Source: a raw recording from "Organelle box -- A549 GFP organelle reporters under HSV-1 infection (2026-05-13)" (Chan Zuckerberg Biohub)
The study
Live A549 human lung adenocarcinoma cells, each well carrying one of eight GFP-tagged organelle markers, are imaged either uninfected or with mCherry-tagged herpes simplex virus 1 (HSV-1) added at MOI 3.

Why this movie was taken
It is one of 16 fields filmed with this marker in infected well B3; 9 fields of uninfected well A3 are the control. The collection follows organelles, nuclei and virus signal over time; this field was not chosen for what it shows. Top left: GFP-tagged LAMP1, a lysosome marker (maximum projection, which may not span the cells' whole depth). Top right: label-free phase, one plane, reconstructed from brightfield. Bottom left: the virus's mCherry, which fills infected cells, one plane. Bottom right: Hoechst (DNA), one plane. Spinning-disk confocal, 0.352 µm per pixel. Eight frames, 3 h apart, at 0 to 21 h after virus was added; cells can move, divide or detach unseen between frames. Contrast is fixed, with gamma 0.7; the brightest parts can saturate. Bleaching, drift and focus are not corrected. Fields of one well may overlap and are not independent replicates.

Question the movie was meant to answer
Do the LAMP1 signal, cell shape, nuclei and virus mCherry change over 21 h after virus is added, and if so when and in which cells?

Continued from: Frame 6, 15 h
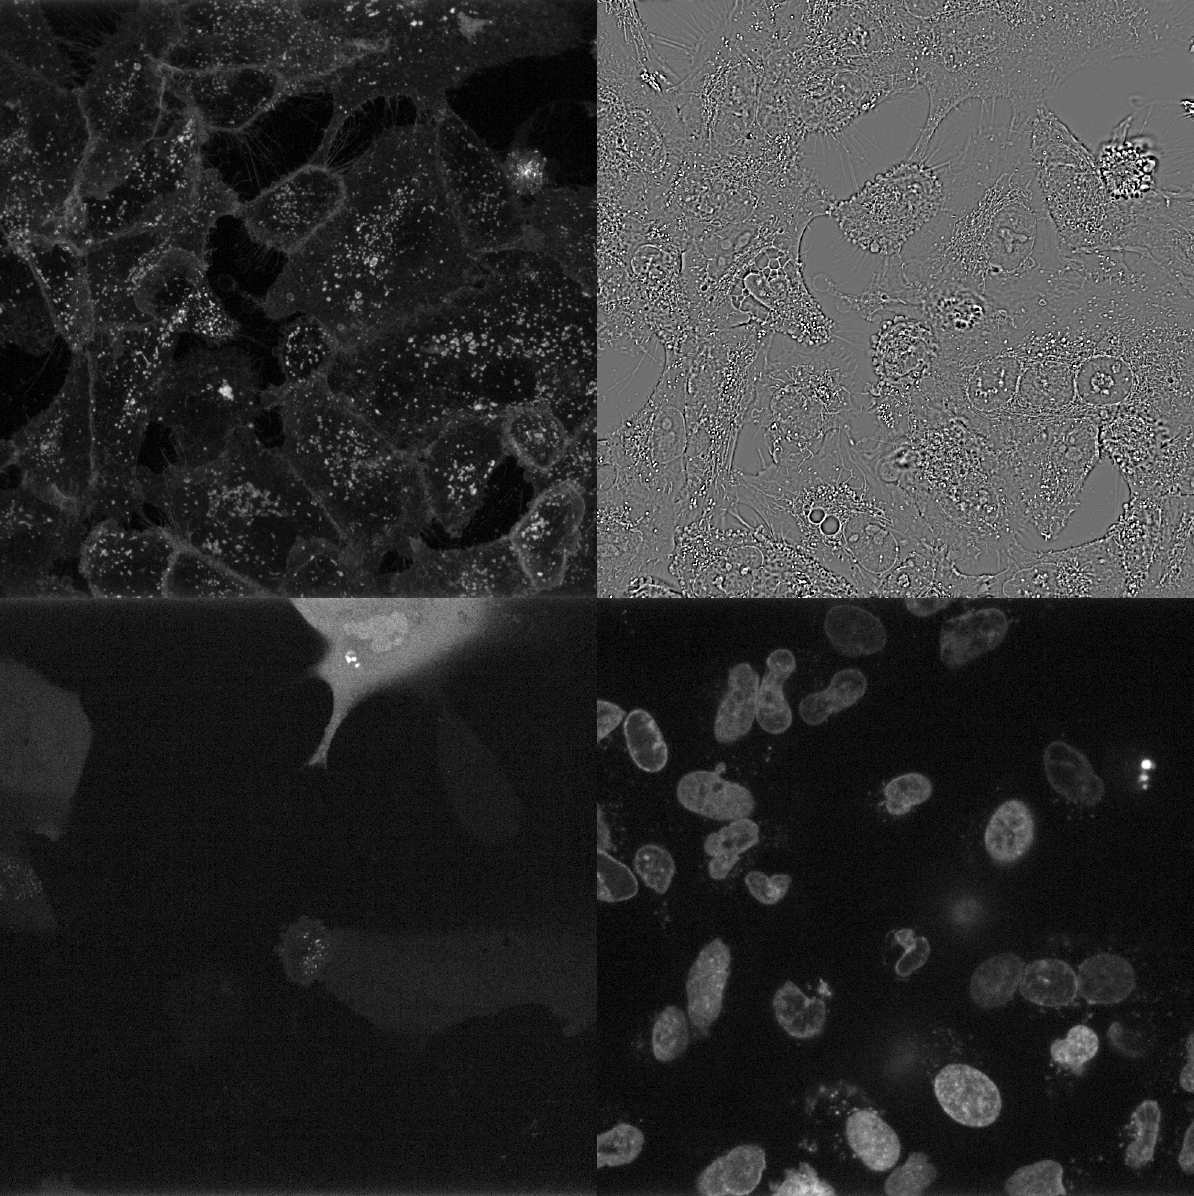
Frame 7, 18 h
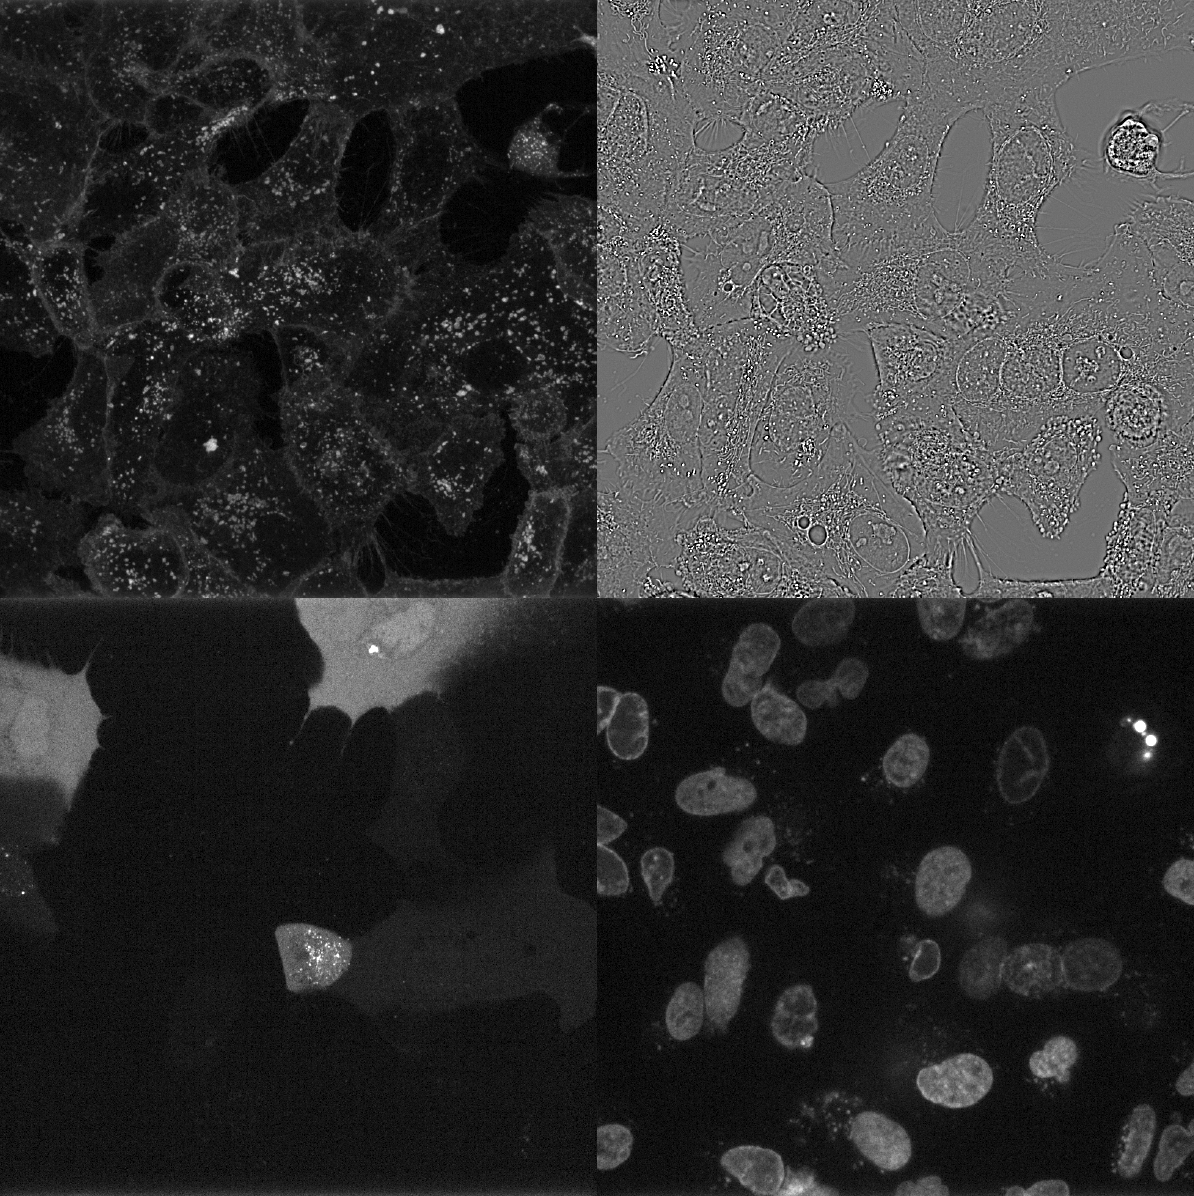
Viral gene expression is accelerating in some cells while hardly changing in others. The upper-left cell's mCherry has jumped nearly fivefold, almost to the level of the early bright cell, whose own signal has risen little. In the multinucleate territory it also stays flat and low, with the three nuclei still abutted.

The cell with the bridged nucleus has respread as its mCherry rose, so its rounding was not terminal. Its nucleus is now a Hoechst rim around a dark interior, and its mCherry specks lie in a LAMP1-rich area, making lysosomal mCherry plausible. The cell at upper right, faintly positive since 15 h, has a similar rimmed nucleus, fitting chromatin displacement despite weak reporter signal.

LAMP1 changes do not scale simply with mCherry. Bright puncta have thinned in the two brightest cells, to a little over half the density in mCherry-negative cells, whereas the multinucleate territory keeps a full complement as its band loosens. The tightest clump is in the barely positive, once-isolated cell, where few other puncta remain. Spreading or lysosome fusion could lower the count as well as loss.

The presumed apoptotic cell has shrunk further. Cells have moved into the central gap while others opened, so open area has grown only slightly.

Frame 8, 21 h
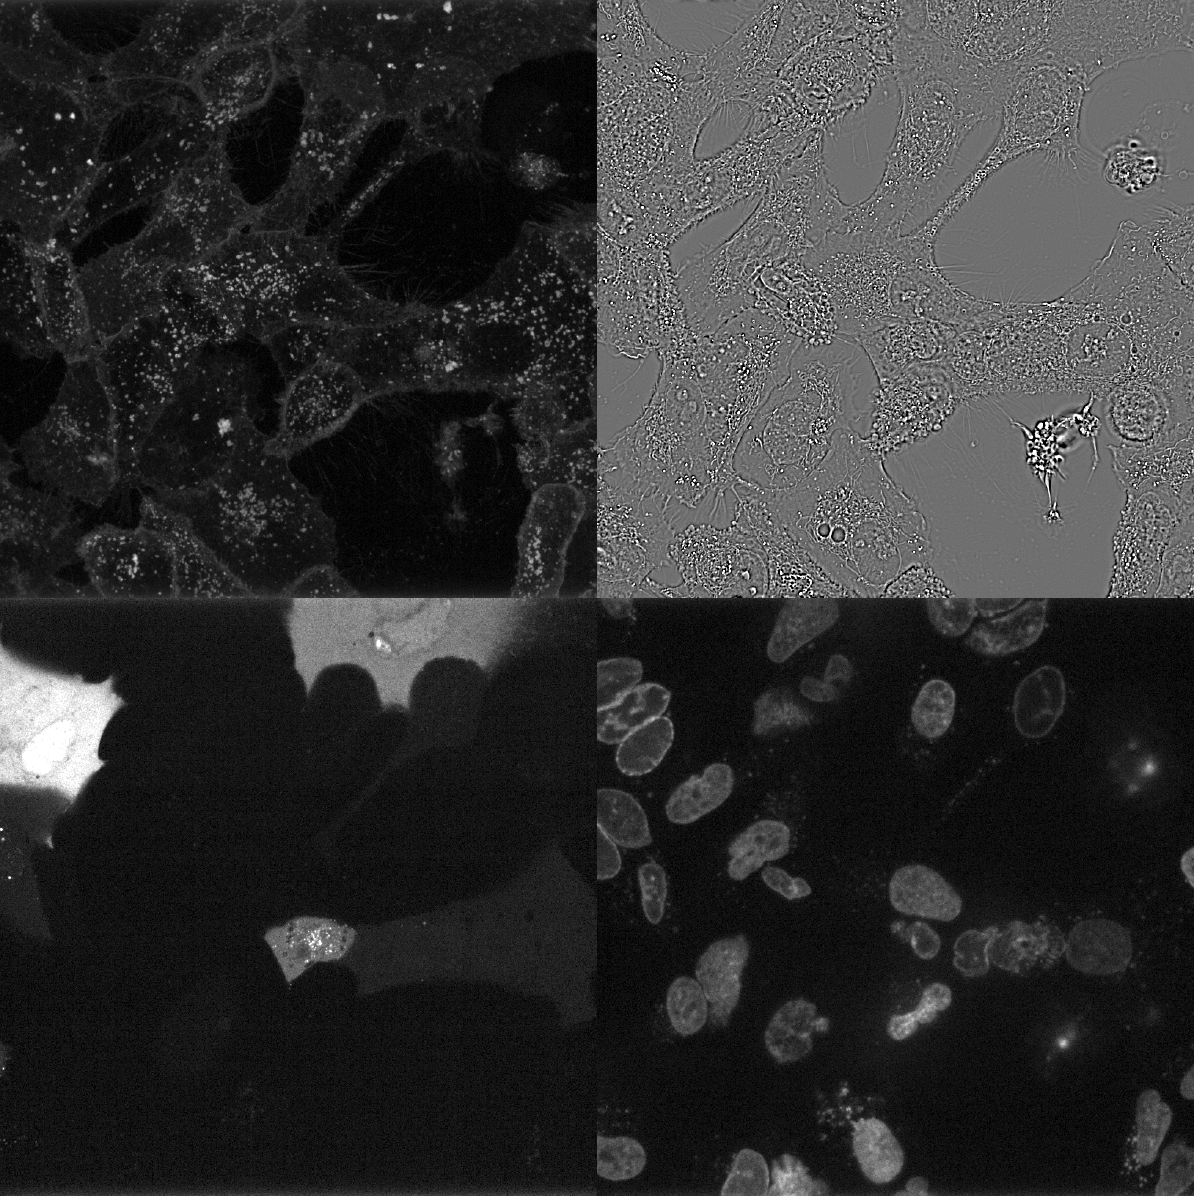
Viral gene expression and cell loss are both advancing, but largely in different cells. The upper-left cell's mCherry has overtaken the early bright cell and now saturates, most strongly in one nucleus; two more rimmed nuclei abut it within the bright territory, from shared cytoplasm or overlap. The early cell has plateaued. Both keep few bright LAMP1 puncta. The multinucleate territory stays weakly positive but has narrowed into a bridge between gaps; its leftmost nucleus is smaller and indented, yet its LAMP1 puncta remain plentiful.

The clearest death is in an mCherry-negative cell at lower right, spread at 18 h, now a shrunken, knobbly remnant with tethers, faint LAMP1 and a compact Hoechst spot. This resembles apoptosis, whether virus-independent or from infection without detectable reporter. Its mCherry-negative neighbour has contracted, leaving adhesive strands, and its nucleus is dumbbell-shaped. The faintly positive upper-right cell has stretched a long tail as another gap opened, but keeps its rimmed nucleus.

The once-isolated cell keeps its LAMP1 clump, faint mCherry and dark-patched nucleus; the apparent nuclear bud coincides with the clump, so it is probably dye-loaded lysosomes. Open area has nearly doubled, to 22%, while it shrank overall in three uninfected fields. That favours an infection effect on adhesion, although dying cells occur there too.

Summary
LAMP1-bearing lysosomes and late endosomes digest cargo and move along microtubules, while HSV-1 expresses its genes and replicates in the nucleus, displacing host chromatin toward the nuclear edge (PMC6832731). At 0–3 h the cells spread and closed gaps, with dispersed LAMP1 puncta and no mCherry above background. By 6 h one cell had become strongly vacuolated and its neighbour had contracted.

Clear mCherry appeared at 9 h. One cell near the upper gap brightened strongly by 12–15 h and then plateaued; an upper-left cell rose late and saturated by 21 h. Three cells with separate LAMP1-lined borders at 6 h lay in one weak mCherry territory at 9 h, and their nuclei abutted from 12 h. Some mCherry-positive cells had bright Hoechst rims around dark nuclear interiors, as expected if replication compartments push chromatin aside.

Open area fell from 14% to 4% by 9 h, then widened to 22% by 21 h. Some cells rounded or contracted and then respread, and two mCherry-negative cells collapsed as in apoptosis, seen at 15 and 21 h. Other cells may have moved out of view, so total loss is uncertain.

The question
Yes for mCherry, partly for the rest. mCherry is essentially background through 6 h, clear at 9 h, then rises unequally in a minority of cells. Uneven onset and level are known for HSV-1 (PMC5671993, PMC6570482). Nuclei change in some positive cells, mainly at 12–21 h, but lobed or folded nuclei also occur at 0 h and in uninfected fields. Gaps widen late here and in two other infected fields, whereas open area ends lower than it began in three uninfected ones. Retraction is therefore probably linked to infection, although starting densities differ and individual retracting cells are often mCherry-negative. Cell death also occurs without virus.

LAMP1 signal per cell area falls about 40% over 21 h, but 30–40% in uninfected fields too, so this is not a viral effect; bleaching or altered expression could cause it. In this field the two brightest cells end with about 40–60% of the bright-puncta density of negative cells, and one barely positive cell gathers its LAMP1 into a clump. The multinucleate territory keeps its puncta. Two other infected fields show weaker or little thinning, and clumps also occur in an uninfected field, so no consistent viral effect on LAMP1 is shown.

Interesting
1. Three cells appear to fuse. Their LAMP1-lined borders at 6 h are largely gone by 9 h, when mCherry surrounds all three nuclei, and the nuclei then abut. Virus-driven fusion is the best explanation, with moderate to good confidence; overlap is less likely. Some HSV-1 mutants form syncytia where their parent strain does not (PMC10535440), and this strain's tendency is unknown. Membrane labelling, minute-scale imaging and two-colour cell mixing would test it.

2. Nuclear remodelling and reporter level are uncoupled: the upper-right and once-isolated cells have rimmed or dark-patched nuclei with faint mCherry, whereas the early bright cell's nucleus was still smooth at 12 h. Reporter strength may therefore be a poor measure of infection stage. I am moderately confident in the mismatch, less so in its cause. ICP4 and ICP8 staining, with viral DNA labelling, would test it.

3. In the once-isolated cell, scattered LAMP1 puncta gather into one clump between 9 and 15 h as faint mCherry appears, and Hoechst dye and an mCherry spot collect at the same place. Lysosome clustering or fusion, with uptake of the reporter, is likely; a viral cause is a guess from one cell. Dextran pulse-labelling, electron microscopy and counts in A3 would test it.

